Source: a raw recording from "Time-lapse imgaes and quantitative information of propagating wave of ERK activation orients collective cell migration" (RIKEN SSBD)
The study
The depositors filmed MDCK (dog kidney epithelial) cells to study how ERK activity relates to collective migration. Other recordings use a circular micropattern, myosin light chain imaging, an ADAM10 inhibitor, or light-driven ERK activation.

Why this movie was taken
It is one of the light-activation recordings. Cells expressing EKAREV-NLS, a nuclear FRET biosensor of ERK activity, are co-cultured with cells in which light activates ERK (CRY2-CRaf, CIBN-EGFP-KRasCT, H2B-iRFP). Left: pseudocolour FRET/CFP ratio; blue is low ERK activity, green intermediate, red high (usual convention, inferred; numeric range unknown). Diffuse red-brown patches without visible nuclei, near the centre and at the top edge, are inferred to be light-responsive cells seen through their EGFP; their colour is not an ERK readout. Right: fluorescent beads in grey, inferred to be markers in an elastic substrate for traction force microscopy; pairing with the left field is inferred. Epifluorescence; 41 frames, 3 min apart (archive-listed), 0 to 120 min; 0.49 µm per pixel after 3x enlargement, each panel about 190 µm wide. The timing and position of the activating light are not recorded. Both stacks were aligned and the beads top-hat filtered, so whole-field drift may have been removed; no force map is shown.

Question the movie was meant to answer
Do ERK activity and position of the biosensor cells, and the positions of the beads, change over the recording, and if so when and where relative to the light-responsive cells?

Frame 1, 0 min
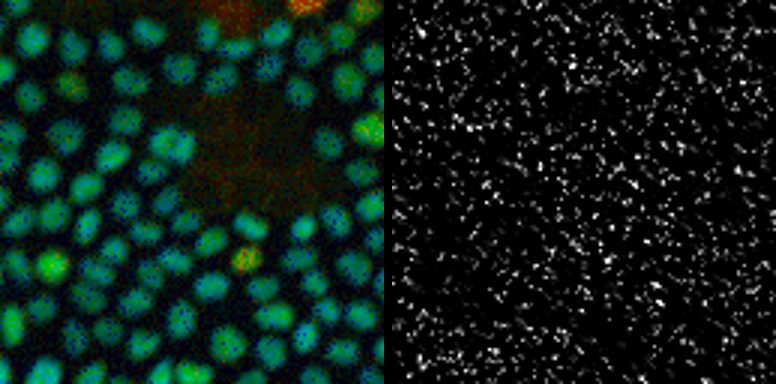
The living system is a confluent MDCK epithelium, a sheet of cells coupled by junctions and gripping an elastic substrate, so that signalling and force can both pass from cell to cell. In the light-responsive cells, blue light should make CRY2-CRaf bind CIBN at the plasma membrane, where Raf drives MEK and then ERK. From other work on MDCK sheets, active ERK promotes shedding of EGFR ligands, which switch on ERK in neighbours, and ERK activity is linked to contractility and movement. The experiment asks whether ERK activation in a few cells changes ERK activity, position and traction in the cells around them.

At this point the sheet looks quiet: EKAREV-NLS reports low to intermediate ERK activity in most nuclei. A few scattered cells read higher, as expected from sporadic pulses in unstimulated MDCK cells, though one frame cannot show pulsing. The nuclei bordering the central light-responsive island, a sensor-free area roughly 70 µm across and probably several cells, are no more active than distant ones, so no ERK gradient surrounds it yet. This is probably a baseline, but the light timing is unknown. The beads give only starting positions; traction cannot be read without displacement from a reference.

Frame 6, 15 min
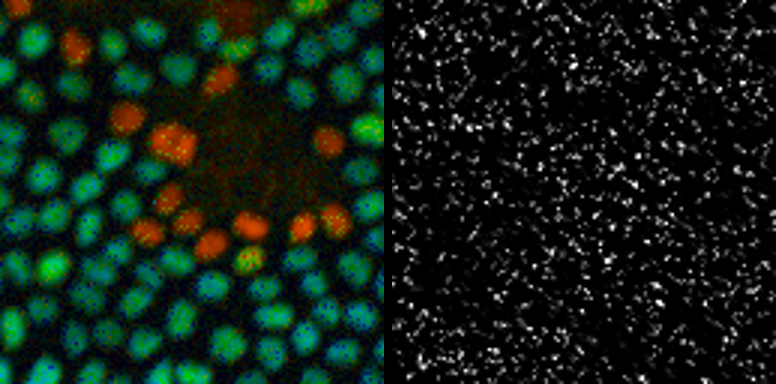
ERK has switched on in biosensor cells bordering the central light-responsive island, so those cells are probably now active and signalling outward. One cell at the island's lower border rises by 6 min, several beside it by 9 min, and cells on the other sides by 12 to 15 min. Each goes from low to high within about 3 to 6 min, a switch-like response.

The likely route is EGFR ligand released by the island cells, acting on neighbours that lack the light tool; mechanical pulling remains possible. Activation is still mostly one cell deep and incomplete, with a few border cells low. It is starting outward: a second-row cell below, whose earlier activity had faded, is rising again. Two cells near the upper-left corner also activate, perhaps from another source near the top edge.

Nuclei move by no more than about 1 µm, so ERK activation precedes obvious cell movement. Beads beneath the cells at the island's lower left may be starting to shift away from it, by 0.2–0.4 µm, but shifts as large occur elsewhere, so a change in traction is not yet certain.

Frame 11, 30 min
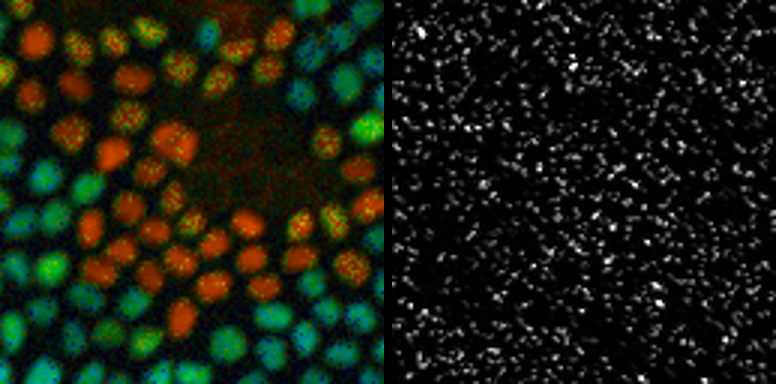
ERK activation is now travelling through the sheet as a wave. Below and to the left of the island, cells switch on row by row, second row by about 18 to 21 min, third by 24, a fourth-row cell by 27 to 30. The front covers roughly 40 µm in 15 to 20 min, about 2–2.5 µm/min, close to the 2 µm/min of ERK waves in migrating MDCK sheets [PMC12377714]. Each cell still rises within one or two frames, and distant cells become as active as near ones. This favours a relay, in which each activated cell probably releases EGFR ligand to the next, over passive spread from the island, which should weaken with distance.

Behind the front, several border cells are beginning to decline, as expected if negative feedback on Raf–MEK–ERK ends each pulse. Spread is uneven: cells at the island's upper right remain low, while the upper-left activity has expanded and joined the island's.

The cells are also starting to move. A few nuclei at the island's lower left, and one at its lower right, shift 2–4 µm toward it, while most move less than 1 µm. Beads beneath the lower-left cells shift the other way, up to about 1 µm away from the island, as expected if these cells crawl inward by pushing the substrate backward. Without an unloaded reference, release of an earlier inward pull would look the same.

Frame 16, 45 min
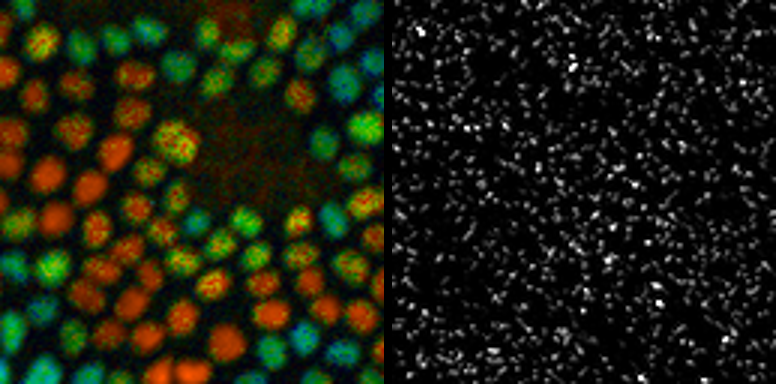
The ERK wave has become a travelling pulse. Its front has reached the lower and left edges of the field, roughly 80 µm from the island and still near 2–2.5 µm/min, without visible weakening, which supports the relay. Behind it, the first-activated cells below the island fall over about 12–15 min, slower than their rise, giving pulses of roughly 30 min. Negative feedback, receptor downregulation or fading input could end them; with the light timing unknown, the movie cannot separate these.

The relay remains patchy: one cell at the island's upper right switches on by about 42 min, but those beyond it stay low, as do a few on the lower left.

Behind the front, nuclei at the island's lower left creep about 3 µm toward it, and border nuclei above, right of and below it move inward by 1–2 µm, so the convergence cannot be drift. In wounded MDCK sheets, cells likewise move against ERK waves [PMC7892579]. Beads beneath the lower-left cells are now displaced about 2 µm in the opposite direction, away from the island, far more than elsewhere. This fits cells crawling inward on the substrate better than cells being dragged passively, which would carry the beads inward.

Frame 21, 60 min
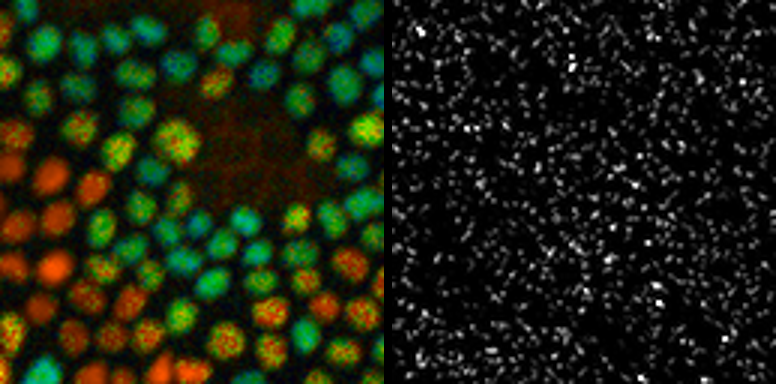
The sheet is now switching ERK off in the order it switched it on. Most border cells below the island reach low activity by about 54 min. The fall then passes row by row downward and leftward, at roughly the front's pace, so each cell seems to run a similar, self-limited pulse, probably ended by negative feedback.

Farther out the relay is still advancing. Lower-left cells that were still low are mostly just late: one jumps to high within 3 min by 48 min, and others follow up to 60 min. A few, such as one at the lower right, still stay low.

At the island's upper and right borders, two cells rise between 54 and 60 min, so local input probably persists, though sporadic pulses are possible.

Many nuclei left of the island creep another 1–2 µm toward it, those below about 1 µm, and those above and to the right 1–2 µm. This convergence, against the outgoing wave, strengthens the idea of ERK-guided movement inward. Beads beneath the lower-left cells are pushed farther out, up to almost 3 µm, and those right of the island shift outward by about 0.5 µm. The substrate is thus still being loaded while ERK falls near the island and stays high farther left.

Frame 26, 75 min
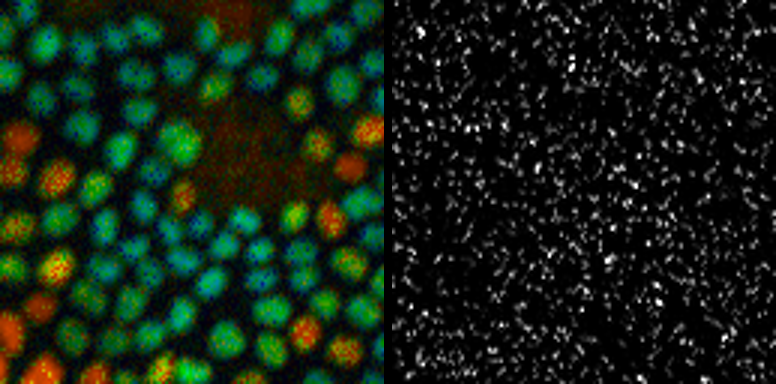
ERK is switching off across the lower and left sheet, and the trailing edge of the wave is nearly at the left edge of the field, where only the outermost cells remain high. Each cell fades over about 15–18 min, again more slowly than it rose.

The relay is also filling gaps. A cell at the lower right that had stayed low becomes high by 66 min while its neighbours are fading, and one in the lower-left corner rises between 69 and 75 min. They were late, perhaps because of a higher threshold.

To the island's right, a border cell peaks from about 63 min, the cell beyond it switches on at 72, and another at the lower right climbs to high by 75. A lower-left border cell also rises, but its recently active neighbours stay low, perhaps because they are refractory. Renewed island input or sporadic firing could explain these rises.

Left-hand nuclei, including outer rows, shift about 1 µm inward and the fastest nearly 3 µm, while most upper-left ones barely move. Beads beneath the lower-left cells gain only a few tenths of a micrometre and stay about 3 µm outward, so the substrate remains displaced although ERK in the cells above it is falling.

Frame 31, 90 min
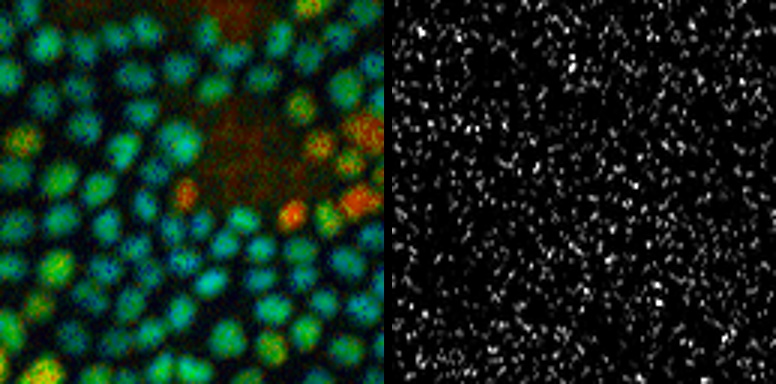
The first wave is dying out across the lower and left sheet. The last high cells at the left edge and lower-left corner fall to intermediate or low, so nearly the whole area returns toward baseline without an obvious second wave.

ERK activity now concentrates at the island's right side. As a lower-right border cell declines from 78–84 min, its neighbour along the border climbs over 78–84 min, and the cell on its outer side jumps from low to high between 81 and 87. This order fits a short-range relay. A right-border cell that peaked at 63–66 min dips to intermediate by 84 and rises again by 90, so some border cells can refire quickly. The lower-left border cell also stays active, yet cells below remain low, perhaps because they are refractory or receive too little ligand.

At the right edge, one nuclear signal whose ratio had been climbing abruptly spreads and dims by 78 min. This is probably nuclear envelope breakdown at mitosis; if so, its high ratio may partly reflect Cdk1, which is known to affect ERK biosensors [PMC7615346].

Left-hand nuclei creep only about another 1 µm inward, so the movement is slowing as ERK falls. Beads beneath them hold their outward displacement of up to about 3 µm with little further change.

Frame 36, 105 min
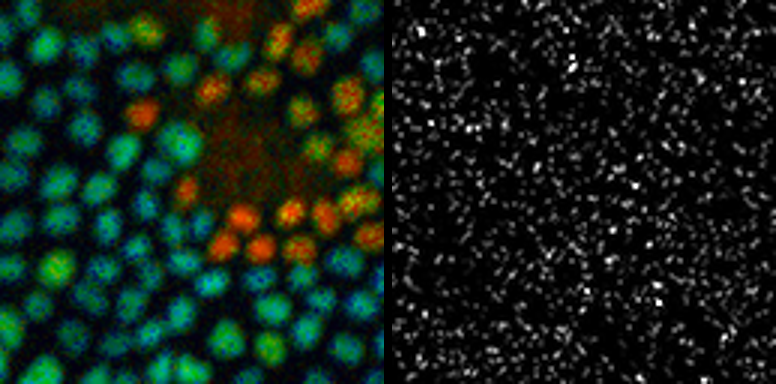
A second ERK wave is leaving the island. Between 93 and 99 min, border cells above and below it switch on, followed by an upper-left neighbour at 102–105. Activation on several sides makes purely sporadic firing less likely and favours renewed island input. Cells near the top-edge patch also rise, so a shared trigger such as new illumination is possible, as is recovery of the neighbours under continuous input.

Below the island, a second-row cell at the lower right fires at 93, beside the border cells already active there; a border cell that completed its first pulse by about 54 min becomes high again by 96, and more second-row cells follow at 102 and 105. That fits a repeated relay: these cells have regained responsiveness, supporting a temporary refractory state. Previously low upper-right cells now join, so they were competent. Several left and lower-left neighbours stay low beside a persistently active border cell, and near the lower edge one cell pulses alone from 93 to about 100 min, so a single active cell does not always recruit its neighbours.

The left-hand nuclei have almost stopped creeping inward, consistent with their low ERK, but border nuclei above and to the right still move 1–2 µm inward. Lower-left beads stay about 3 µm outward instead of springing back, so low ERK does not release this deformation.

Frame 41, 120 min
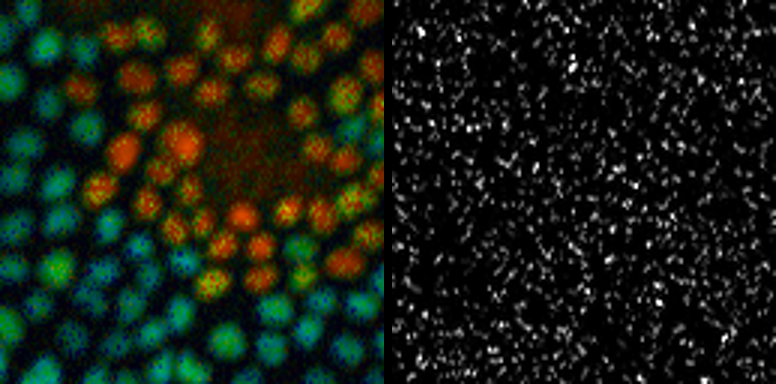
The second ERK wave has spread outward around the island. A large left border cell switches from intermediate to high between 108 and 111 min, along with the neighbour on its outer side; lower-left border cells follow at 114–117, and second- and third-row left cells by 120, roughly 2–3 µm/min, similar to the first wave. These lower-left cells had stayed low beside a persistently active neighbour, so their response now supports recovery from refractoriness. Below, the front reaches the next row at 114–120; above, activity bridges to the top-edge patch, so two sources may contribute. One lower-right cell is already fading.

At the right edge, the diffuse high signal loses its high ratio between 105 and 111 min, and two compact, low-ratio nuclei emerge by 114 while neighbours stay high. This strengthens the mitosis reading. The fall could reflect loss of Cdk1 activity at mitotic exit, and low daughters also fit zebrafish work in which ERK is shut off at mitosis and returns later [PMC7615346].

Most left-hand nuclei shift by less than 1 µm, while several right-border nuclei and one left-border nucleus move about 2 µm inward. Lower-left beads creep outward by another 0.3–0.5 µm. The recording ends mid-wave, so whether this is a renewed pull driven by the second wave remains open.

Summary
Within this MDCK sheet, ERK activity passes from cell to cell, probably by released EGFR ligand, although mechanical coupling is not excluded. The sheet is mostly quiet at 0 min. From 6 to 15 min, biosensor cells bordering the light-responsive island switch ERK on. The activity then spreads row by row at about 2–2.5 µm/min, reaching the lower and left field edges by about 45 min without obvious weakening, as expected of a relay. Each cell turns on within 3–6 min and fades over about 15–18 min, giving pulses of roughly 30–35 min that probably end by negative feedback; both speed and duration resemble ERK waves in migrating MDCK sheets [PMC12377714]. By 90 min most of the sheet is low again, except right of the island. A second wave leaves the island from 93 min and is still spreading at 120 min. Meanwhile nuclei converge on the island: those at its lower left creep roughly 6–13 µm, mostly between 15 and 90 min, and many border nuclei on the other sides 4–11 µm. Beads beneath the lower-left cells move the opposite way, up to about 3.5 µm away from the island, mostly between 15 and 60 min.

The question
Largely answered for what changes, not for why. ERK activity rises first beside the island (6–15 min), farther out by 30–45 min, falls in similar order by 60–90 min, and rises again from 93 min (compare 0, 30, 60, 90 and 120 min). Activity near the top-edge patch may be a second source. Nuclei move inward from several sides, which drift cannot explain; left-hand cells move about 0.3 µm in the 24 min before their own activation and about 2 µm in the 24 min after. Beads also move: mainly in a patch at the island's lower left, which shifts outward from about 15–18 min, reaches almost 3 µm by 60 min and then largely holds; right of the island they shift outward by about 0.5 µm. Traction therefore probably changes, but forces are not computed and no unloaded reference is shown. Without light timing or a light-off control, the link to optogenetic activation remains inferred: in an unpatterned-light companion recording of a circular MDCK island, ERK waves also arise with no recorded stimulus.

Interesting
1. Cells fire repeatedly, at different intervals. Many first-wave cells below and left of the island fire again about 90 min or more after their first activation, and lower-left cells ignored an active neighbour before responding after 114 min, which suggests a temporary refractory state. Yet some right-border cells rise three times, 24–57 min apart, so any refractory period is shorter there or the input differs. I am moderately sure. Vary the interval between light pulses, and block EGFR or ligand shedding.

2. Substrate and cells move in opposite directions at the island's lower left. This fits cells crawling toward the island by pushing backward, rather than an island that contracts and drags its surroundings inward. Release of an earlier inward pull, or contraction of cells farther left, could also shift the beads outward. The beads stay displaced after ERK falls, and the area enclosed by border nuclei shrinks by about 28% without reversing, so ERK may start the movement without being needed to hold it. The motion is fairly certain, the cause is not. Compute traction from an unloaded reference, with myosin or MEK inhibition.

3. A probable dividing cell at the right edge reads high while its signal is diffuse (78 to about 105 min), then yields two low-ratio nuclei by 114 min among active neighbours. Cdk1 may affect the sensor, or ERK may be shut off through mitosis, as in zebrafish [PMC7615346]. Division is likely; the cause of the ratio change is open. Test with a mitotic marker, a phosphorylation-dead sensor and phospho-ERK staining.

